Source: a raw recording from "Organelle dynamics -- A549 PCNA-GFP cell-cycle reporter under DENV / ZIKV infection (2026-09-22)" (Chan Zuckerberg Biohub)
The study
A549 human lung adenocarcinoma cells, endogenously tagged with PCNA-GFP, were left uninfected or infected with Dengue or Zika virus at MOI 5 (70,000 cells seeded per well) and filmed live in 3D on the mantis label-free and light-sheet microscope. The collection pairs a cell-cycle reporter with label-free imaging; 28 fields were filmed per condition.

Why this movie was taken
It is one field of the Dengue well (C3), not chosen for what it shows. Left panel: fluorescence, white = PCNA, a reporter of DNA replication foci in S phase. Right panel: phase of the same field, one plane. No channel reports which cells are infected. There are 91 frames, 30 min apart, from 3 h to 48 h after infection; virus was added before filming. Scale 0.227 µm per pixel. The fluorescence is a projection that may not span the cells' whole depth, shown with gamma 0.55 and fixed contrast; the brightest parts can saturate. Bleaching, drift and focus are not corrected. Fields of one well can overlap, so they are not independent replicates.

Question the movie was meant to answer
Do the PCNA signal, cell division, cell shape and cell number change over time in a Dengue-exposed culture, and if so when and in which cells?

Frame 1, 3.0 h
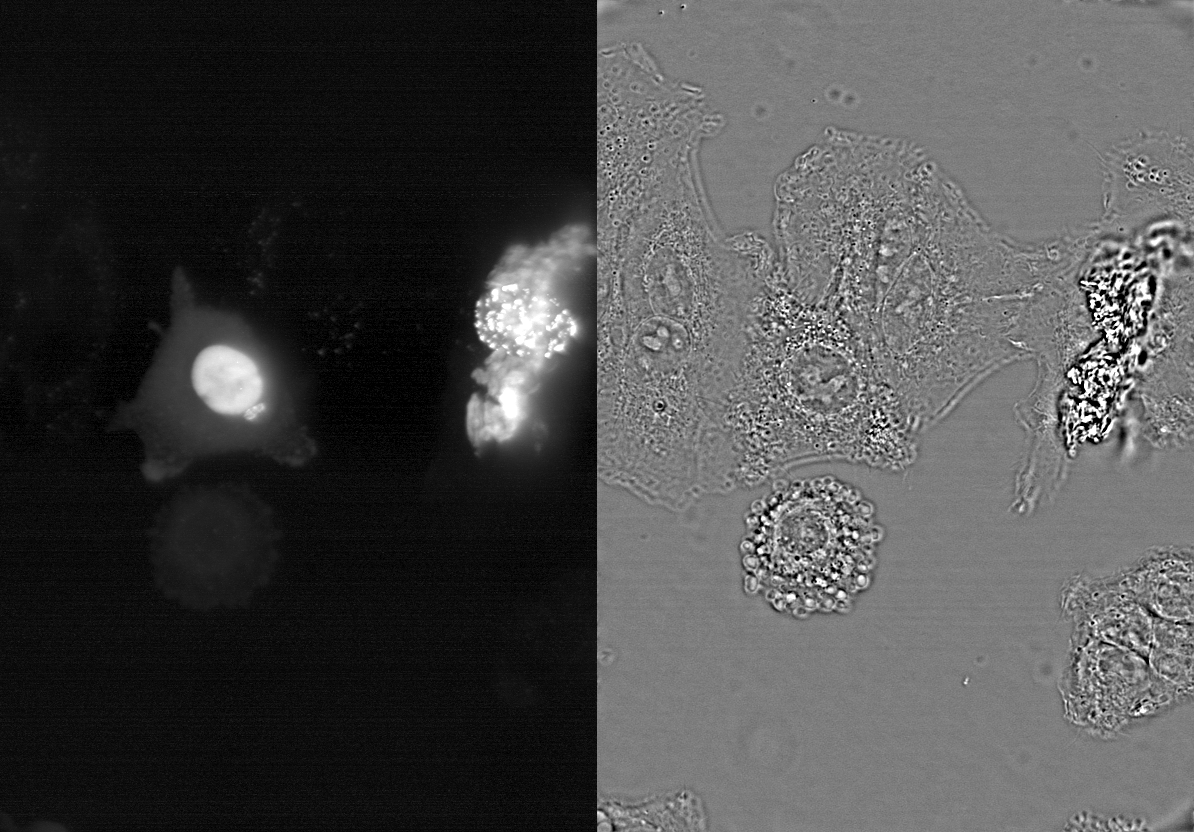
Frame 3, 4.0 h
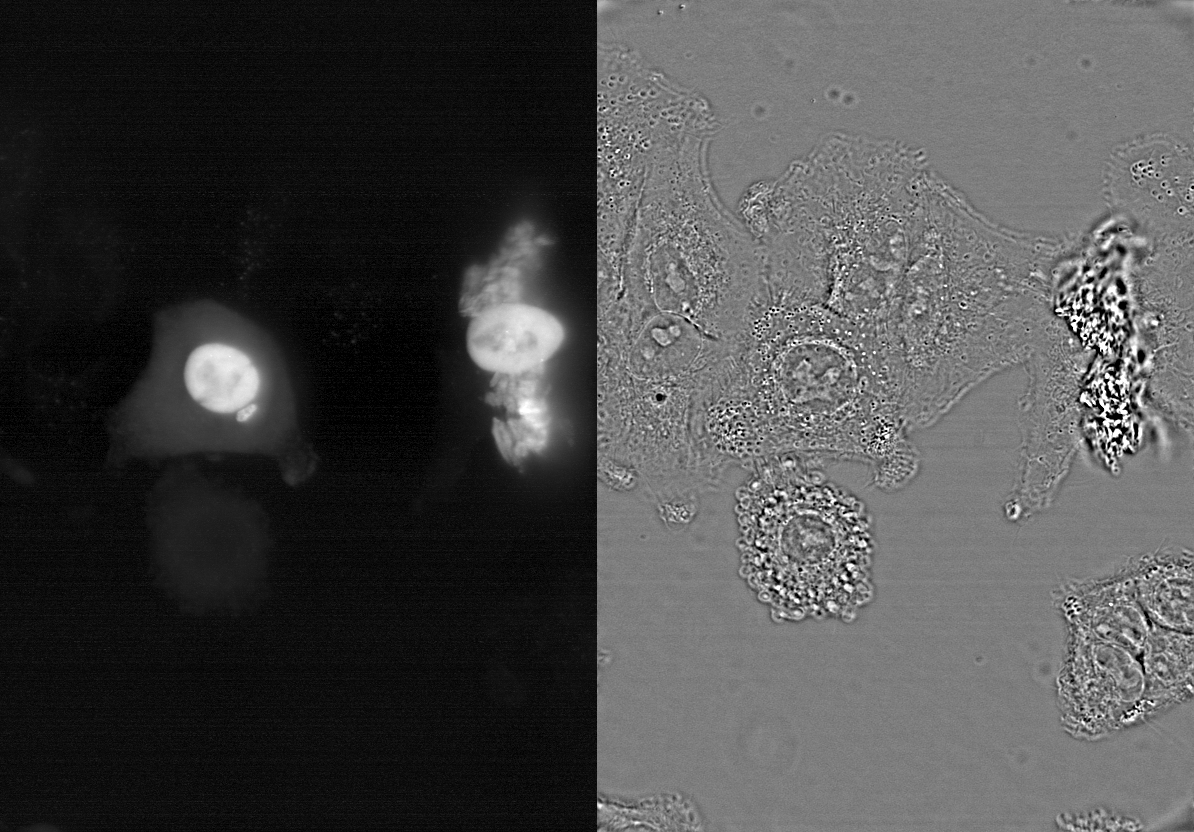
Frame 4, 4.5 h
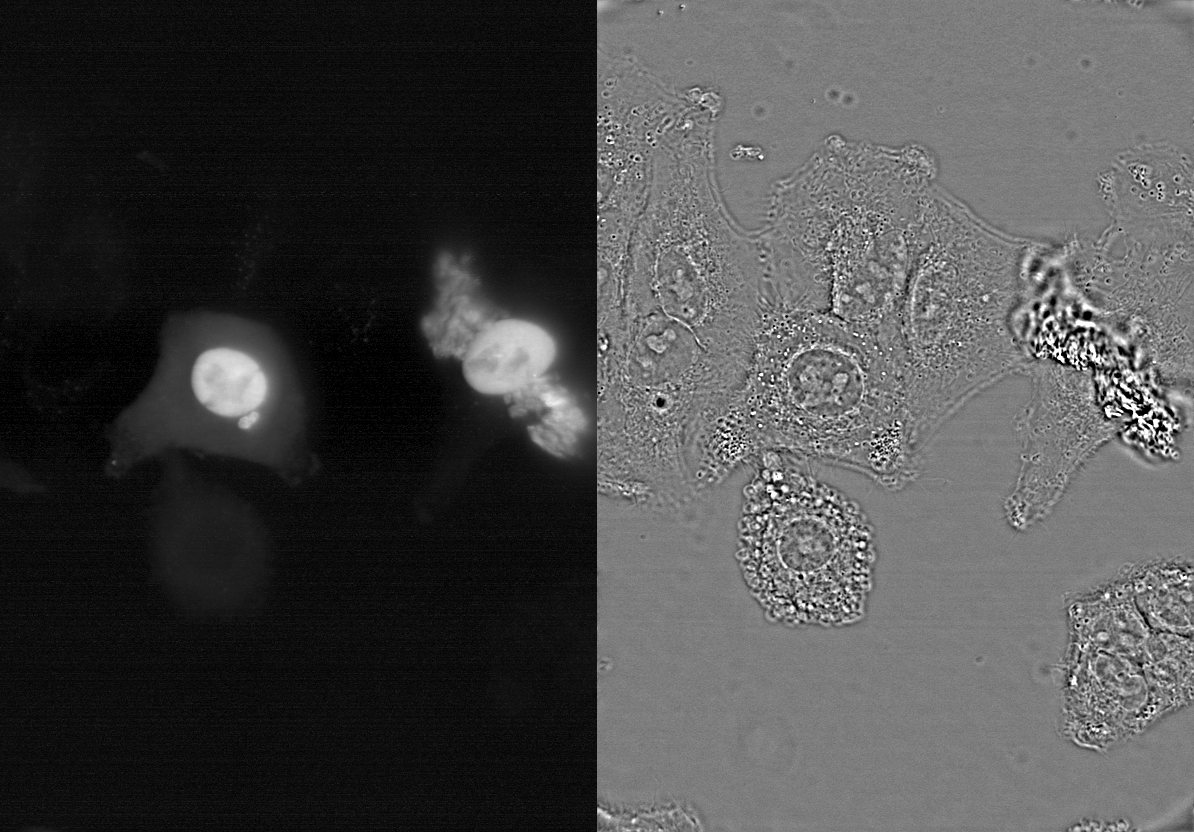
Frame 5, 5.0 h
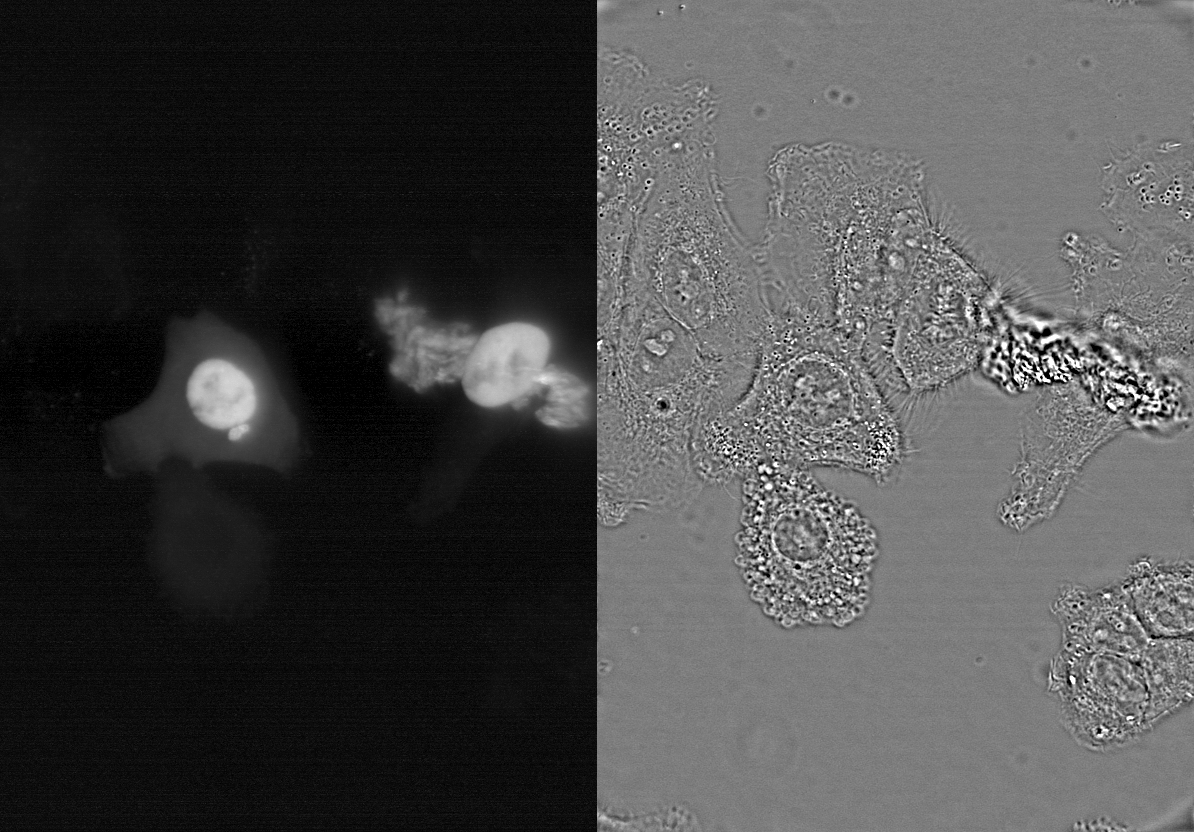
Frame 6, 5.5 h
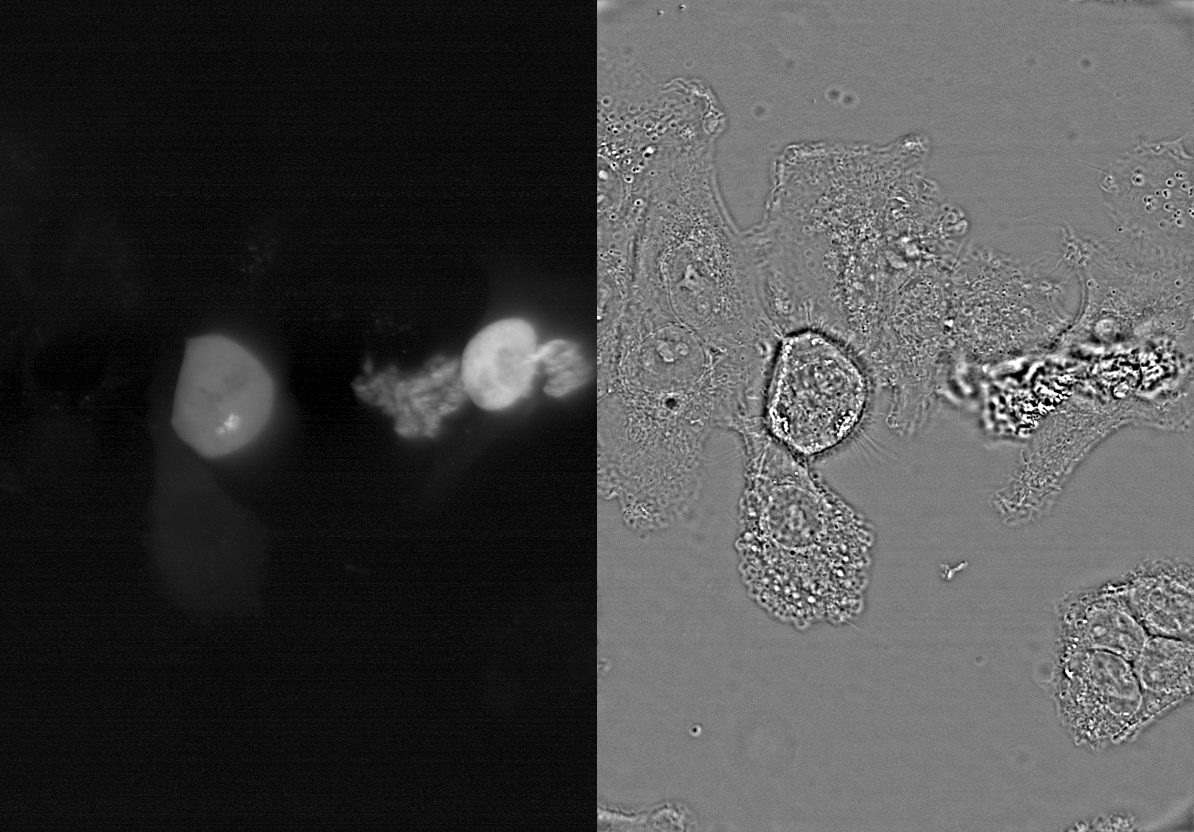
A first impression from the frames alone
Clumpy PCNA body beside a G2 nucleus stays bright through mitosis and its puncta pass to both daughters. Seen: a small clumpy PCNA body lies beside the nucleus at 3-5 h. It stays bright at 5.5 h while the rest of the PCNA spreads through the rounded cell, lies at one end of the PCNA-poor metaphase line with smaller puncta along it at 6 h, and puncta then lie in both daughters near their contact until about 15 h. Known: soluble PCNA disperses at mitosis, so retained clumps suggest clamps still loaded on DNA, trapping, or aggregation. Inference: under-replicated micronuclear DNA was carried into mitosis with its clamps. The split to both daughters is unusual, because fragments of ruptured micronuclei usually go mostly to one cell.

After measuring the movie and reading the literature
Bright replication-protein clumps appear in both daughter cells
In one of 16 dividing human lung cells compared, a small body beside the nucleus still showed bright clumps of the DNA-replication protein PCNA during division, and similar clumps then sat beside the nuclei of both daughter cells for hours; whether the clumps contain DNA was not tested.

What could not be tested comes first. No channel shows DNA, replication or PCNA exchange, and the single phase plane shows no counterpart to the body. The clumps are seen; that they are PCNA clamps on micronuclear DNA is inferred.

A cell about to divide normally loses its bright nuclear PCNA, because most of it is then soluble and spreads through the cell (established knowledge). One cell here departs from that locally. From 3 to 5 h a smooth, bright nucleus, as in G2, has a small clumpy body touching it, about as bright as the nucleus itself. At 5.5 h the nuclear PCNA spreads but the clumps stay. At 6 h a main clump lies at the end of the chromosome plate, with fainter dots on and off the plate. At 6.5 h each daughter holds a cluster near the new boundary.

This was seen in 1 of 16 rounded or mitotic cells compared. Clump contrast is 0.75-0.94 in this cell, 0.13 in a neighbour dividing in the same frame, and 0.09-0.23 in 14 cells from two uninfected movies and one Zika movie. None of those was known to have a micronucleus, so they show that the clumps are not routine in mitosis, not how micronuclei usually behave.

Both daughters receive a substantial share. One flux measure gives about 25 and 23 units against 43-55 in the mother; a stricter one ranges from near-even to about 3:1. An even split is therefore not established. The signal also drops to 11 at metaphase and is higher later. Projection depth or focus could do that, but so could release and reloading of PCNA between frames. Projection could also misplace dots relative to the plate. It could not easily create the clumps, which are unsaturated and recur in 21 consecutive frames. Granules in dark cells are 8-15 times dimmer.

One cluster lasts until its cell blebs at 16 h; the other fades by about 18-21 h.

The most likely reading, at about even odds, is a late or incompletely replicating micronucleus whose bound PCNA was not fully unloaded. The nearest paper opened filmed PCNA foci in micronuclei up to mitotic entry and found micronuclei in both daughters in 11% of divisions (PMC6051344). Micronuclear chromosomes can also replicate abnormally in mitosis (PMC7347108). The first reader called the split unusual, but the one-daughter rule holds for pulverised chromosomes; 57% of intact ones segregate normally (PMC10307639).

The main rival, a DNA-free PCNA-GFP aggregate, fits the long life, extranuclear position and off-plate dots. The body predates 3 h, so a viral cause is not indicated. What is left as new is one cell showing such clumps through mitosis into both daughters.

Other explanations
1. PCNA-GFP aggregate or condensate without DNA, perhaps in a lysosome. About 27%. For: it survives mitosis, lasts over 9 h, stays outside daughter nuclei, and has spots off the plate. Against: position and texture like a replicating micronucleus; no such granules in 15 other mitotic cells, though none is known to be a matched case.
2. Micronuclear, lagging or bridge DNA carrying PCNA through damage or repair, or reloaded with PCNA during or after mitosis. About 18%. Clusters facing each other at the cleavage plane fit a lagging or bridging chromosome; the signal dip at frame 7 fits release and reloading.
3. Autofluorescent granules. About 3%. Granules in dark cells are 8-15 times dimmer, but no cell without GFP is available.
4. Projection, focus or other display effect. About 2% for the clumps themselves; it could readily account for the metaphase dip and for the apparent position of spots on or off the plate.
A viral cause is not indicated: the body is present at 3 h, infection of this cell is unknown, and there is one event.

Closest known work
Nearest, opened at passages: PMC6051344. RPE-1 cells with PCNA-mCherry and H2B-GFP; PCNA foci in micronuclei timed, with records ending at mitotic entry; most replicated little, about 40% near-normally. After photo-switching, chromatids stayed as micronuclei in one daughter in 60% of divisions and in both in 11%. Same: PCNA foci in micronuclei, and inheritance by both daughters as a minority fate. Left as new: PCNA clumps seen through metaphase and for hours beside both daughter nuclei, in 1 cell, without proof of DNA.
- PMC10307639 (opened at passages): 88% of pulverised micronuclear chromosomes go unequally to one daughter; 57% of intact ones segregate normally; without CIP2A fragments go to both. So a split is not unusual unless the chromosome is pulverised, which is not shown here.
- PMC7347108 (opened at passages): bridge stubs and micronuclear chromosomes undergo a burst of DNA replication in mitosis, shown by EdU and RPA. No PCNA passage was returned.
- PMC4956615 (abstract only): PCNA retained on DNA into G2/M in elg1 yeast. Differs: yeast mutant.
- PMC9968706 (opened at passages): fates of micronuclei in HeLa; no PCNA passage returned.

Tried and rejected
- An automatic mitosis finder gave 662 hits, mostly nuclei; true mitoses were picked by eye from its crops, and the control crop sheet was cut at 120 of 154, so not every mitosis was measured.
- Corrected on review: the comparison is 14 cells in other movies, not 15; and the near-equal split was narrowed, because boxes overlapped in frames 8-10 and a second measure gave unequal shares at some frames.
- Two automatic searches for extranuclear PCNA bodies failed the positive control and are not evidence. An earlier version gave no output, and one script failed on a missing module.
- Phase gave no counterpart to the body.
- Saturation was excluded; autofluorescence was made unlikely.
- Some detections measured in a check are interphase nuclei (such as other8 frame 1, one in other7 frame 43, one in other9 frame 3) and were left out.

